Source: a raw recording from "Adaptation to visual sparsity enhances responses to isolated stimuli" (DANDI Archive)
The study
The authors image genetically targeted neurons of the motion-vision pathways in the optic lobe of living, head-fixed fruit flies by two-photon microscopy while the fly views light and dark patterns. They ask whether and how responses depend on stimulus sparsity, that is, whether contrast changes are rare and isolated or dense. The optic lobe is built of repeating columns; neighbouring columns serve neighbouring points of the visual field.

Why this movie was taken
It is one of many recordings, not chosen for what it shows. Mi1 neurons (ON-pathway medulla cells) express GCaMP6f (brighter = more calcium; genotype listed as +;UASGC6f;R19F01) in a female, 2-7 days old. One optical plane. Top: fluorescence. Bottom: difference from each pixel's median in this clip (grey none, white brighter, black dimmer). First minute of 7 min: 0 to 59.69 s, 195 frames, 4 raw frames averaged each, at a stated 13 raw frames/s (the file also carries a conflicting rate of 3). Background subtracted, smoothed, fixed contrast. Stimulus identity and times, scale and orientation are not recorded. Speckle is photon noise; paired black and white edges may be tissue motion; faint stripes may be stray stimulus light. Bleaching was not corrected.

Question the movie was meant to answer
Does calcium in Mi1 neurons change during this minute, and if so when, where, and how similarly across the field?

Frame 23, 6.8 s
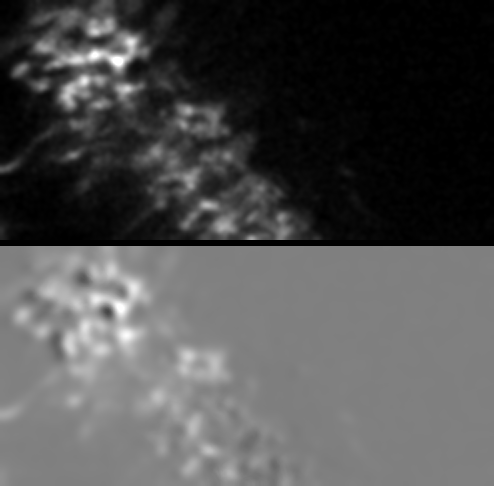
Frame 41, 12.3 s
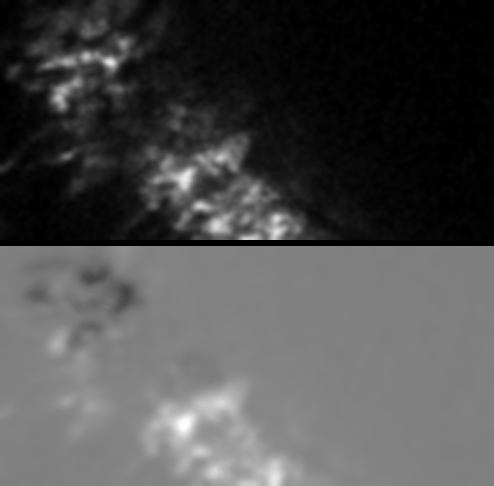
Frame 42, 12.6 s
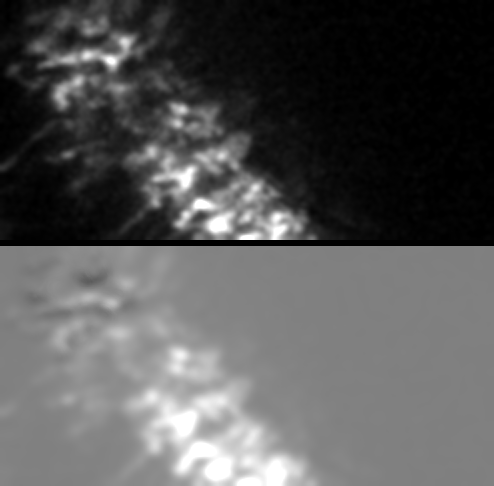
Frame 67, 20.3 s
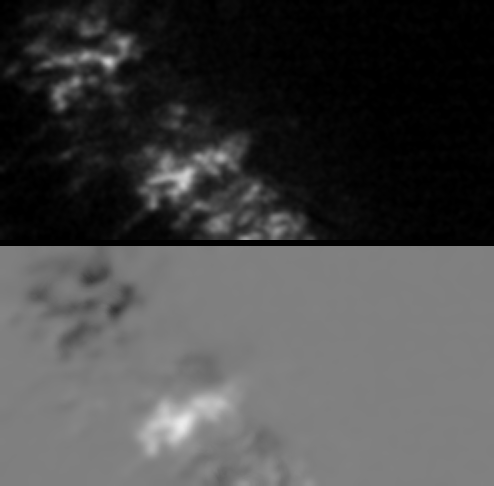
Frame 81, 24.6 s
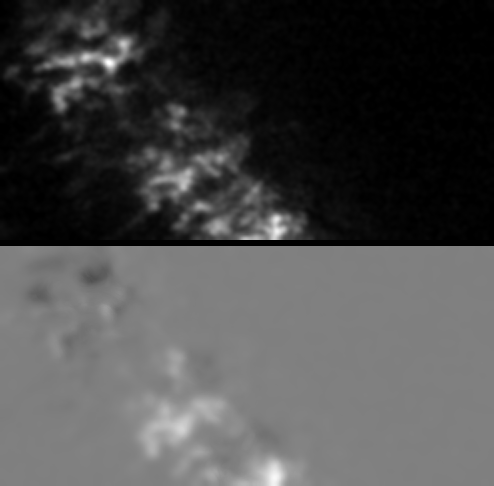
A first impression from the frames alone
Shared calcium rises form two interleaved series, each repeating about every 12 s, with opposite leading ends. The notes describe rises about 6 s apart, but the intervals themselves seem to alternate. Upper-led rises (6.8, 19.1, 31.1, 43.4, 55.4 s) and lower-led rises (12.6, 24.9, 36.9, 49.2 s) each repeat every 12.0 to 12.3 s. The gap is 5.8 to 5.9 s from an upper-led to a lower-led rise, and 6.2 to 6.5 s in the other direction. One frame is 0.3 s, so the asymmetry is close to the resolution, but it keeps the same sign throughout. A bright edge or bar sweeping to and fro, or two alternating directions in one cycle, would give both the unequal gaps and the reversed lead (inference). A fixed line-scan order cannot reverse the lead. The matching times in a second fly, recorded in the notes, point to the stimulus.

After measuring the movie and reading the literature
Mi1 activity leads from alternate ends
About every six seconds Mi1 nerve cells across the imaged strip of a fly's visual brain light up within roughly a third of a second, alternately starting from one end and from the other (9 of 9 times, in each of two flies at nearly the same times), most likely because a light pattern, never recorded in the file, passed in front of both animals in opposite directions in turn.

What cannot be tested comes first: there is no stimulus log, the raw 13 Hz frames are not available, and the source paper could not be read. The cause is inferred; the pattern of activity is measured.

Mi1 cells are columnar ON neurons, so a bright feature crossing the visual field should light neighbouring columns in order, and reversing its direction should reverse the order. After the first seconds the band of arbors brightens nine times. The upper end leads at one rise and the lower end at the next, 9 of 9 times, by 0.14-0.24 s. A second fly, also in its first minute, does the same 9 of 9 times at nearly the same times. Two other estimators agree, as do registered frames and unmasked regions.

The unequal gaps are not a property of the whole band. The cycle is 12.15 s everywhere, but the gaps are 5.96 and 6.19 s at the upper end, where the difference is not significant, and 5.55 and 6.60 s at the lower end. A place off the midpoint of a to-and-fro path would have this short and long wait.

Could processing have made it? Averaging four frames blurs the lag and underestimates delays near 0.1 s, but recovers 0.2-0.3 s, and simulated unequal kinetics did not reverse sign. Projection does not apply: this is one plane. The excerpt covers one of seven minutes, so persistence is unknown. Fixed scan order cannot reverse the lead.

Evidence against my reading: the main movie's upper-led profile fits a step better than a line, although the other three mean profiles favour a line; lags as activity falls are noisy; a null from eventless times does not separate the result; and one T4/T5 movie alternates in sign at the same frames, with scattered lags and no rhythm. Sign alone is therefore not specific; the case rests on shared rises, consistent lag and profiles, and the match between flies. The rises at 0.3 and 3.6 s lie outside the sequence.

I conclude that the stimulus reversed its spatial order on alternate passes (about 88%); continuous motion is favoured (about 65%) but stepwise patterns remain possible. Whether it was an edge or a bar is unknown. The claim covers two flies only; a later Mi1 recording and three T4/T5 recordings lack the rhythm.

This is ordinary retinotopy. The nearest opened paper shows a retinotopic wave in T3 dendrites as a bar crosses the eye (PMC10115446); another starts T4/T5 recordings with moving edges (PMC13211874). What remains is the same kind of order in Mi1 and the timing of an undocumented stimulus.

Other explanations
(1) Two alternating stepwise patterns, each lighting one half first: about 25%. For: main upper-led profile fits a step. Against: the other three mean profiles favour a line. Frames of 0.31 s cannot settle it.
(2) Full-field flash with fixed regional kinetics, or line-scan order: under 3%. Neither reverses the lead; simulated kinetics with drifting sampling phase did not flip sign.
(3) Stronger drive crossing half-maximum earlier: about 3%. The later region is relatively stronger (r +0.47, +0.27).
(4) Spontaneous waves or fly behaviour: about 2%. Timing is shared by two animals from recording start.
(5) Tissue motion: about 2%. Shifts of up to about 5 displayed pixels occur going into events, but lags are unchanged after registration and with unmasked thirds.
(6) Stray stimulus light: under 2%. No step outside the tissue.

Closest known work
PMC10115446 (opened for passages), nearest: T3 dendrites in medulla layer 9 show a robust retinotopic wave as a bar sweeps across the retina, with responses to both front-to-back and back-to-front bars. Same: travelling columnar activation, both directions. Differs: T3, known stimulus. Left as new: only the same kind of order in Mi1, and the recovered timing of an undocumented stimulus.
PMC13211874 (opened for passages): Mi1 GCaMP6f rises at light onset; T4/T5 recordings start with ON and OFF edges in four directions for ROI selection. Differs: another laboratory; no Mi1 retinotopic delay in the passages read.
PMC8371135 (opened for passages): background on T5 inputs only.

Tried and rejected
Centre-of-mass lag at random eventless times: SD about 0.6 s, and by that test the result does not stand out (0.40 and 0.35). I judge it uninformative because lag is undefined without a rise, and report it as a result against. The half-rise lag at the same frames in four rhythm-free movies is equally ill-defined, and one alternates by sign. Split-half noise (0.005 s main) covers only two events. Stronger-drive hypothesis not supported. Order of the 0.3 s rise abandoned: one preceding frame. Sweep speed not estimated: no scale or column map.

